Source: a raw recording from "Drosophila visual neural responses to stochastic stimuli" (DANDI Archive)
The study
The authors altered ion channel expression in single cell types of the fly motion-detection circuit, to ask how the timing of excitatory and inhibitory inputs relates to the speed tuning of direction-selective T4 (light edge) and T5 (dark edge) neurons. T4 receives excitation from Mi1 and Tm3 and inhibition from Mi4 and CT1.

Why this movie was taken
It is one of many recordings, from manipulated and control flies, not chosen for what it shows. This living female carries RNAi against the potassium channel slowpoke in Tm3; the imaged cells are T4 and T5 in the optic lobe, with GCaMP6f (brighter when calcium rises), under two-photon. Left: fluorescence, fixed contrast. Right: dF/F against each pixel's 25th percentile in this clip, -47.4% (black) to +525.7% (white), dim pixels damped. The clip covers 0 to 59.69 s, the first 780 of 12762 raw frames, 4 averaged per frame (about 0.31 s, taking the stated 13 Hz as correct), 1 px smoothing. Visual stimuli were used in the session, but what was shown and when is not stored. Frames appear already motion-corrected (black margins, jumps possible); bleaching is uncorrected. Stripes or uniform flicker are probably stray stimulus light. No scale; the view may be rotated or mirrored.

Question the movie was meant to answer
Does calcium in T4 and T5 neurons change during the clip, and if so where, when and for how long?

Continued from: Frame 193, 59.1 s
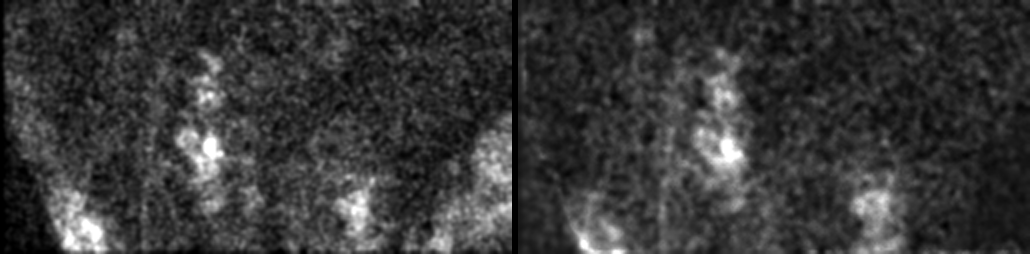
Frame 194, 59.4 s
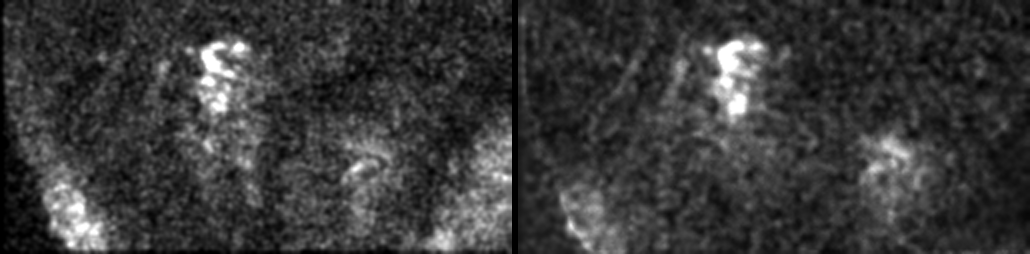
The fifth T4/T5 wave has moved another step away from the neuropil edge where it began, and its leading terminals now respond strongly. The swelling that dominated at 59.1 s drops to haze within 0.3 s, while GCaMP6f fills the weaker swellings ahead of it and a hooked arbor at the front, probably terminals of one or a few cells. A similar hook fired at 11.4 s, 48 s or four cycles earlier, which further supports a repeating edge driving many of the same cells.

The field nearer the bright patch advances the same way but becomes more diffuse. The outer band holds its peak, nearly three times its resting brightness at its active end, while its active zone shifts slightly along the band, as retinotopically ordered dendrites would. Faint new strands near the band may be axons.

Light outside the tissue is still rising, as in the first and third waves, the only other ones in which the band responded strongly. T4 driven by a bright edge is therefore the best reading, although no cell-type label confirms it, and the effect of slowpoke loss cannot be judged from this fly alone.

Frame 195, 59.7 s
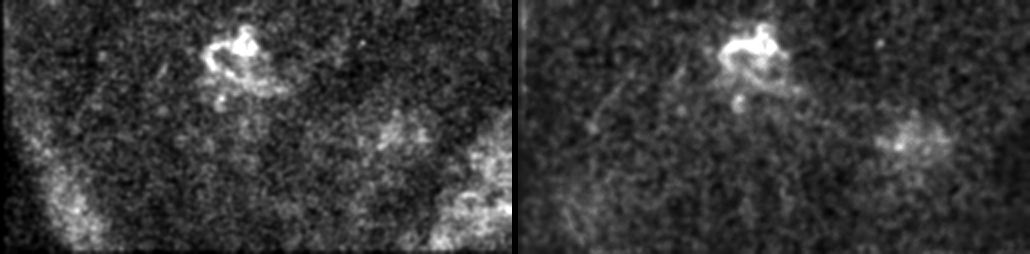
The fifth T4/T5 wave is still running as the clip ends, and its strongest calcium has passed to the far side of the hooked arbor. That side was only weakly active at 59.4 s; GCaMP6f now fills it as a dense knot joined by a bright arc to the rest of the hook, while the hook's rear limb dims and the strong swelling behind it falls to a faint remnant. The arc stays bright through both frames, so it could be one arbor whose branches peak at slightly different times, or neighbouring cells overlapping.

The field nearer the bright patch advances the same way as a weaker, diffuse zone. The outer band's rise has halved but is still close to twice its resting level at its active end, so the probable T4 dendrites are losing their drive while calcium in terminals remains high. The first wave ended similarly.

Calcium therefore rises in five brief waves about 12 s apart, probably driven by a repeating moving stimulus. Stray light rises through the first, third and fifth waves and falls through the second and fourth, so bright edges driving T4 and dark edges driving T5 probably alternate. Slowpoke's effect cannot be resolved here.

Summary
T4 and T5 compare signals from neighbouring points in visual space and fire to edges moving in a preferred direction. Depolarization opens voltage-gated calcium channels, and GCaMP6f brightens in their processes. These neurons rested for most of the clip, then responded in five waves about 12 s apart: 10.2 to 12.6 s, about 22.2 to 24.9 s, 33.8 to 36.0 s, about 46.2 to 48.3 s, and from 58.5 s until the clip ended. One swelling lingered after the fourth until about 50 s.

Within a wave, neighbouring terminals handed activity on, each typically active for about 0.5 s, while two fields advanced in parallel. Waves one, two and five ran one way; waves three and four ran the opposite way and used different strips. Stray light rose through the odd waves and fell through the even ones, and the outer band, probably T4 dendrites in M10, responded only in the odd ones. Bright edges driving T4 and dark edges driving T5, sweeping back and forth, are the likeliest cause.

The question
Yes: calcium clearly changes. It rises mainly in beaded, terminal-like processes of the central neuropil, probably lobula plate, in two strips at a time. One end of the outer band roughly triples in brightness in the odd waves. The bright patch, probably cell bodies, changes by a third at most. The complete waves last roughly 2 to 3 s. The frames at 12.0, 34.8 and 59.7 s show activity; 0.0 s shows rest.

The movie answers where and when clearly, and how long partly: waves leave the view, the fifth is cut off, and 0.3 s frames and GCaMP6f blur brief events. Other flies of the dataset, controls included, show responses in the same time windows, so the stimulus sets the rhythm. One control, with the Mi1 driver alone, had responses at least as long (about 0.6 to 0.8 s per site), so slowpoke loss shows no prolongation here, but single flies cannot exclude an effect.

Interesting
1. Stray light and the outer band both separate odd from even waves. In other work T4 answers moving brightness increments and T5 decrements [PMC5582866]. The Mi1-driver control's band likewise responds only while light rises. Confidence is moderate to high; test with stimulus logs and T4- or T5-specific drivers.

2. Waves one, two and five use the outer pair of four parallel strips, waves three and four the inner pair. Lobula plate layers run front-to-back, back-to-front, up and down [PMC5582866], so an oblique edge moving to and fro could recruit layers 1 and 4, then 2 and 3. Waves one and five match frame by frame 48 s apart, so four stimuli probably cycle. Confidence is high for the pattern, moderate for the layers; test with cardinal and oblique edges of known direction.

3. The outer band rises by 30 to 40% near 8, 32 and 56 s, 2 to 3 s before each odd wave and without matching terminal firing; one swelling also responds weakly about 1 s before wave three. T4 dendrites may sense the start of brightening before terminals are recruited. Confidence is moderate for the events, low for the cause; test with stationary brightening and with voltage imaging.

